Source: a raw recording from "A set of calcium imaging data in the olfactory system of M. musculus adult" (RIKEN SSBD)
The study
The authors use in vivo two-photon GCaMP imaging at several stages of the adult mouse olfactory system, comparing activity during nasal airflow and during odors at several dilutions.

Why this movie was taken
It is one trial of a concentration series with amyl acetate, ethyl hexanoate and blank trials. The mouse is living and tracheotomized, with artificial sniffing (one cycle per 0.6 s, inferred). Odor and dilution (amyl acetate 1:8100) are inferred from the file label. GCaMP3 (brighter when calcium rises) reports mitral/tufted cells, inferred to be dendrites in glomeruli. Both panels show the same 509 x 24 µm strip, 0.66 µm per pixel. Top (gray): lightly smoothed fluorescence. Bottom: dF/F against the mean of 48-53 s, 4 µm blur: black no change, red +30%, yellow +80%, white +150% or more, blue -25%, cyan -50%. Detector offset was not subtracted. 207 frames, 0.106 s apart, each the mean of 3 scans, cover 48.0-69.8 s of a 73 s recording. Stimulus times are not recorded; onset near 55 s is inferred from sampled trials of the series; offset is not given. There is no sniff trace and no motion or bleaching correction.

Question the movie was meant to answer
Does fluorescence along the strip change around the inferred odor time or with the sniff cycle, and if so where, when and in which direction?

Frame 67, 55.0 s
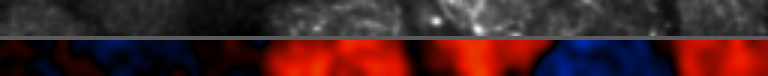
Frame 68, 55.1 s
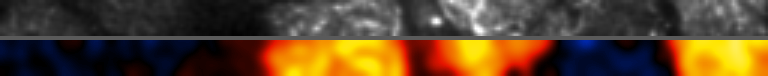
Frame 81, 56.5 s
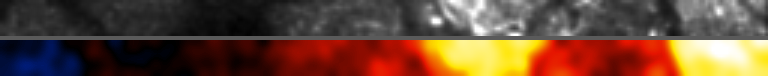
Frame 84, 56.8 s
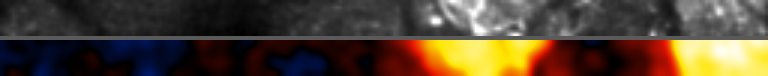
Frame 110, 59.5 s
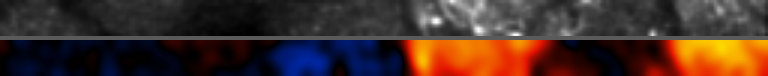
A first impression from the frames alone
One glomerular patch bursts, is suppressed for about 5 s, then becomes excited again after the probable end of odor. Frames: calcium nearly doubles at 55.4 s, is about 10% below baseline from 57.4 to about 62.7 s, crosses baseline near 63.7 s and reaches about 40% above it by 66-68 s. It is still about 23-25% up at 69.8 s. Its fine processes brighten and dim in place, and over the same seconds the brightest patch falls, so a shared focus shift fits poorly. Known: inhibition, presynaptic gain control and adaptation can each shorten an odor response. Inference: a very sensitive receptor channel may be driven into block or strong inhibition within about two sniffs and recover as odor thins, passing back through its effective range. An active offset or rebound response is the main alternative. In the notes, stronger amyl acetate and ethyl hexanoate trials gave burst and suppression without re-excitation by 69.8 s, which suits slow clearance delaying recovery. The excitation lasts over 5 s, long for a simple rebound spike burst.

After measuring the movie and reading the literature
Smell patch fires, falls silent, then fires again
In one of four odor trials opened, one cluster of smell-relay nerve endings in a mouse brain fired at odor onset, went quiet for about five seconds, and became active again in the same fibres a few seconds after the odor probably ended; why it did so was not tested.

First, the limits. The full sequence was seen in 1 of 4 odor trials, in one glomerulus of one mouse, with no same-dilution repeat, no odor or valve trace and no receptor-axon imaging. What happened is well measured; why is untested.

Mitral and tufted cell dendrites in one glomerulus (P) more than double in brightness at amyl acetate 1:8100 onset, sink 14-18% below baseline from 57.4 to 62.7 s, then climb from about 63.5 s to a second maximum at 67.3 s. My gray-panel values (+70%) exceed the offset-included dF/F panel (about +43%), which the first reader's numbers match. The same fine processes brighten both times (map correlation 0.95) and a mostly unresponsive region stays registered. Projection, averaging or excerpting is an unlikely cause: this is a single plane, three-scan means give about 5.7 samples per sniff, nothing in P is clipped, and averaging cannot create a ten-second sequence in one patch. The excerpt does end at 69.8 s, so later re-excitation in other trials could be missed, and the fixed black level inflates percentages.

During suppression P's sniff-locked pulse falls about five-fold while a neighbour keeps its own. Low-signal GCaMP3 nonlinearity may exaggerate this. The pulse returns earlier in the sniff than before odor, in all thirds of P. That would fit odor drive, but against it, the bright patch at the same time sits at 58-60 degrees, not near P's 4 to -9, and the late activity is mostly tonic.

Odor probably ended near 61 s (inferred). Burst then silence with lost rhythm occurred in 3 of 4 odor trials (this one, amyl acetate 1:300, ethyl hexanoate 1:100). Silence lasted to the end at 1:300; at ethyl hexanoate 1:100 P regained baseline near 69 s without overshoot; ethyl hexanoate 1:8100 gave a weak burst only; the blank nothing. Longer silence at the stronger amyl acetate dose (one trial each) speaks for the clearance idea; absence of overshoot and of any dose giving sustained excitation speaks against. A dose-dependent offset response is equally likely. Lateral release is weaker: the bright patch correlates with P at -0.87, +0.92, -0.08 and -0.01 across odor trials.

The nearest opened paper reports on-and-off responses in 28 of 500 output glomerular measurements, not seen in inputs (PMC8474650). Left as new is the silent, rhythm-poor interval and its length at two doses. The source paper and PMC6666444 could not be opened, so even this may be in print. It is best treated as a new case of a known kind. The decisive test is recovery delay across repeated dilutions with measured odor, imaging receptor axons alongside output.

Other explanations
1. Circuit offset response or post-inhibitory rebound (about 40%). For: on-and-off responses are known in bulb output glomeruli and were not seen in inputs (PMC8474650); P's late phase differs from the concurrently active bright patch. Against: slow 3-4 s rise lasting over 5 s, absent before 69.8 s at the stronger dose; a dose-dependent offset mechanism could still do this.
2. Release from lateral inhibition by a neighbour (about 15%; could overlap with both). For: in this trial P is anticorrelated with the bright patch (r -0.87) and the slow spot at its edge (r -0.86). Against: bright-patch r is +0.92 in amyl acetate 1:300 and -0.01 in ethyl hexanoate 1:100; the spot (r -0.88, -0.47) follows P's silence but with no fixed threshold (P crosses zero with the spot near +130% in one trial, near +40% in the other); -0.16 in ethyl hexanoate 1:8100.
3. Motion, focus, bleaching, clipping (about 2%): contradicted by checks.
4. Spontaneous state change (about 3%): blank and baselines show nothing of this size, but one trial cannot exclude it.

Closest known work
Nearest opened: PMC8474650 (passages): mouse bulb output glomeruli; 28/500 measurements have both an on and an off response, 2/500 off only; not seen in input measurements. Same: on and off activity of output glomeruli in single trials. Left as new: seconds of below-baseline silence between the two with near loss of sniff rhythm, and a longer silence at a stronger dose (two doses only).
PMC11908152 (passages): 39% of categorised M/T glomerulus responses rise then fall with concentration, more so in sensitive ones. Different: compared across concentrations; stated not to be rapid adaptation; no post-odor re-excitation in passages read.
PMC3578271 (passages): OFF responses in 3% of juxtaglomerular cells and 2% of glomerular regions, latency following odor duration. Different: dye-loaded tissue; no on-silence-off sequence in passages read.
PMC4219419 (passages): mitral cells occasionally show off responses; none in almost 1000 external tufted cell-odor pairs.
PMC8059884 (passages): suppressed M/T calcium nearly always accompanied by suppressed glutamate input; 3.5% biphasic.
PMC6597857 (passages) and PMC4585128 (no match): nothing on this sequence.
PMC6666444 (peripheral adaptation at high odor concentration; not in the open collection): known by title only, may be closer.

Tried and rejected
Focus, motion, clipping. Bright patch as sole suppressor (sign of correlation not consistent). Spot as fixed threshold. Unlisted intermediate dilution refused. Odor-like sniff phase as proof of odor drive: weakened, because the bright patch at the same time is at 58-60 deg, and the size of the shift depends on assumed frequency. Phase during the initial burst not measured (about two cycles). Phase test is post hoc.

